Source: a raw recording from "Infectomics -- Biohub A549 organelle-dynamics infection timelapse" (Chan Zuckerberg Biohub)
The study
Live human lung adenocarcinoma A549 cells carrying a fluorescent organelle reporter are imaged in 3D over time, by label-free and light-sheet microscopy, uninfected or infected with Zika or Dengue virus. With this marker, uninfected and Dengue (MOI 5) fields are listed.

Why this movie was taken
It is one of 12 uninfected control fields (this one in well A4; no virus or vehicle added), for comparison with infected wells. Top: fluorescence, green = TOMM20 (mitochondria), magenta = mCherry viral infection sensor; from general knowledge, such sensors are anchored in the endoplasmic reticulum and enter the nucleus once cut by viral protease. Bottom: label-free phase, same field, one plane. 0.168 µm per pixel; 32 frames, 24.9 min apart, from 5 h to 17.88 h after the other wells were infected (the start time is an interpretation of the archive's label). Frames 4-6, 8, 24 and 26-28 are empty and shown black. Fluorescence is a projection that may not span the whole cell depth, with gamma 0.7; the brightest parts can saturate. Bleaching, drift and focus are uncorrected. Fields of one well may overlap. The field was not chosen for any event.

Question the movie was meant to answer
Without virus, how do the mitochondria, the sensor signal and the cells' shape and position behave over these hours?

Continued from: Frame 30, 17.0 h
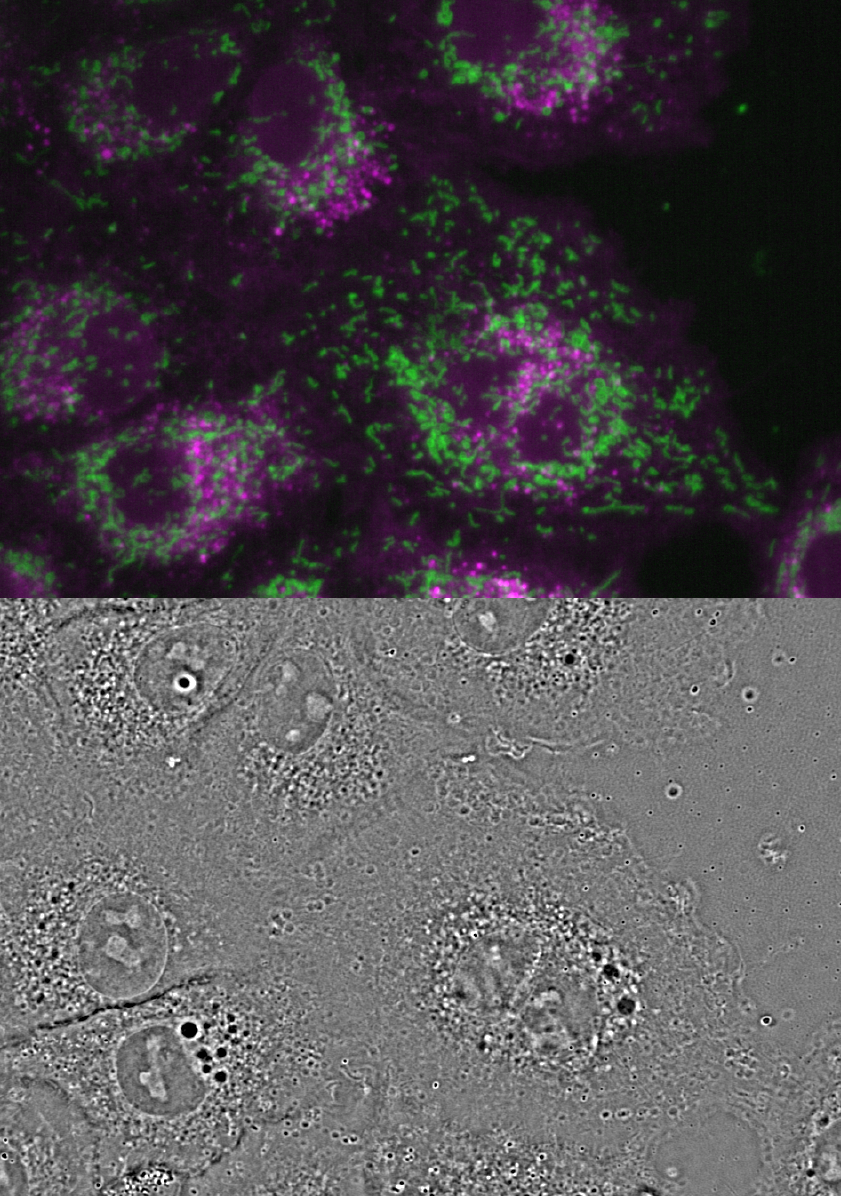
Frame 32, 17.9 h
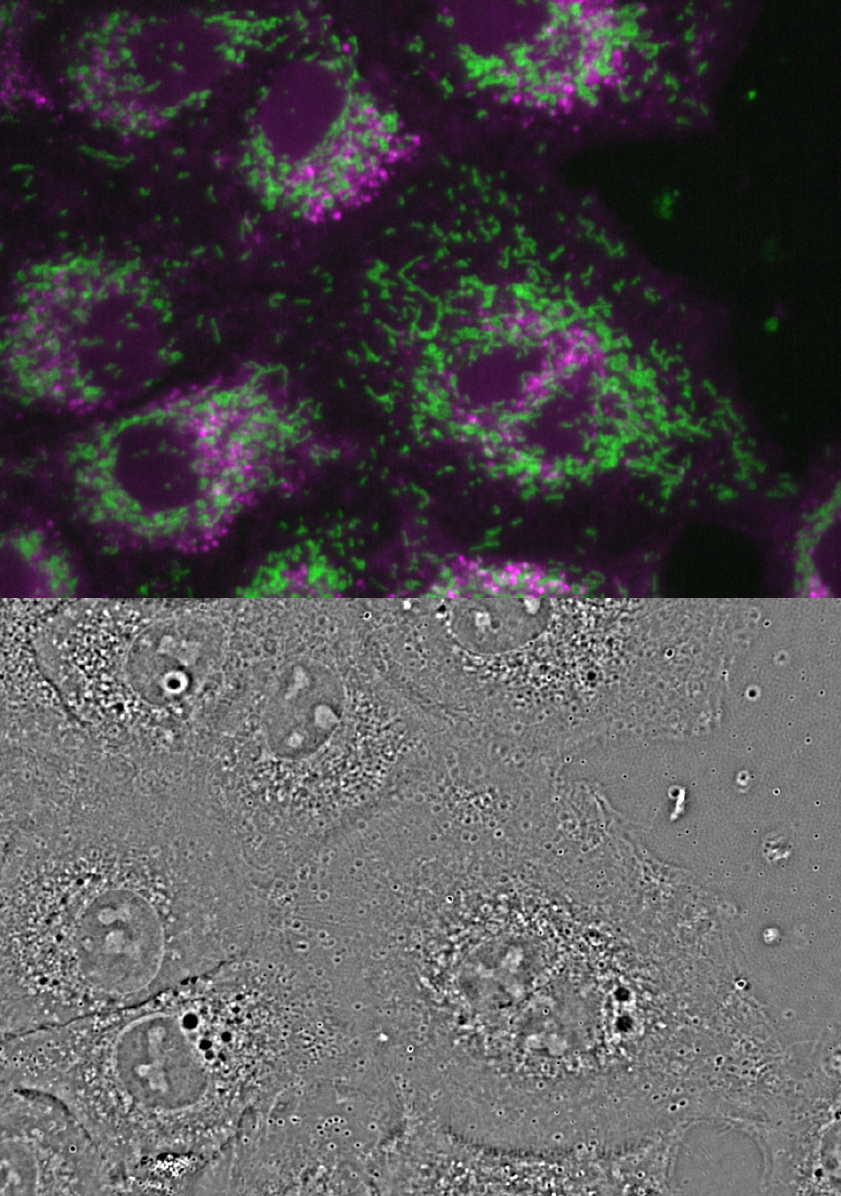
The large cell is redeploying its mitochondria rather than steadily filling its periphery. The string below the nuclei had largely broken up by 17.5 h, and by 17.9 h few mitochondria remain there, while long, partly branched tubules extend on the side facing the upper cell and many lie toward the right-hand neighbour. Transport along microtubules, with some fusion, would fit, though softer focus at 17.5 h prevents following individual mitochondria. The 17.0 h outward supply was thus short-lived on the lower side. There, a dark, serrated contour now marks the border with the cell below, perhaps a ruffle or overlapping edge.

The cells have filled part of the notch between the large cell and its upper-right neighbour, and most refractile bodies have left that margin, leaving a small cluster.

The two nuclei remain distinct, with sensor puncta between them. The upper cell's nuclear haze stands out, but not clearly beyond earlier variation. To the end, this field shows that mobile mitochondria, shifting polarity and baseline nuclear sensor occur without virus.

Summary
Uninfected A549 cells crawl and spread by actin-driven protrusion, while microtubule transport, fusion and fission probably redistribute their mitochondria. Free space fell from about 43% of the field at 5.0 h to 17% at 16.6 h and 14% at the end. Thin sheets usually advanced before mitochondria entered them.

An upper cell very probably divided unseen between 5.8 and 7.5 h, and the two resulting cells had flattened by 8.7 h. The nearer one aligned mitochondria in a process along the large cell until 9.6 h, then polarized, with its nucleus and mitochondria on opposite sides by 12.1 h; its mitochondria stayed mainly on one side afterwards. The left-hand cell reversed its polarity: its nucleus moved toward the large cell by 13.7 h, leaving most mitochondria behind it until at least 16.6 h.

The large cell kept a perinuclear mitochondrial mass while its peripheral tubules gathered, dispersed and were redirected locally. Its refractile bodies followed a different course. It probably had two nuclei from the start, clearest from 16.6 h. Sensor puncta stayed near nuclei, alongside a smooth nuclear haze present from 5.0 h.

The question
The movie answers this partly. Mitochondria remain perinuclear but rearrange within 25–50 minutes, with rods and long tubules coexisting (8.7, 12.1, 17.9 h). Sensor puncta persist. Smooth nuclear signal differs between cells but does not rise: it stays nearly level in the left-hand cell after 8.7 h and declines somewhat in the upper cell. Many nuclei in a dengue-infected field of this plate are several times brighter, so the baseline is distinguishable from strong sensor activation, though the dimmest dengue nuclei overlap it. Cells spread, change polarity and crowd together (5.0 versus 16.6–17.9 h), and none visibly dies.

Empty frames hide the probable division and 15.4–16.2 h. Changing focus alters overall mitochondrial brightness up to twofold between neighbouring frames and limits judgements of length, while uncorrected bleaching limits intensity comparisons. One field with few cells cannot set the normal range; other control fields and matched infected wells are needed.

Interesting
1. The large cell is probably binucleate. Two outlines with nucleoli appear at 16.6 and 17.9 h, and two mitochondria-poor pockets over separate nucleoli at 5.0 h suggest that this predates the movie. Failed cytokinesis or fusion could explain it; a lobed nucleus is less likely. Test with a DNA and nuclear-envelope stain in 3D, and earlier tracking.

2. The large cell's refractile bodies move from scattered clusters (5.0 h) to marginal arcs (8.7, 12.1 h), then mostly disperse, often apart from mitochondria. Redistribution is clear, but identity is not: they could be lipid droplets or endocytic vesicles. Test with BODIPY and LAMP1 labels, plus brief nocodazole or actin inhibition.

3. The upper cell keeps a nuclear sensor haze without virus (8.7, 12.1, 17.9 h), whereas the nucleus of the cell below the left-hand cell is darker than its cytoplasm. I am fairly confident of a nuclear pool, but not of its cause: free mCherry, which also enters nuclei of uninfected HeLa cells [PMC13399571], leaky cleavage or out-of-focus signal. Test with optical sections, a cleavage-resistant sensor and blotting. LAMP1 could show whether the puncta are lysosomal, a tentative reading.

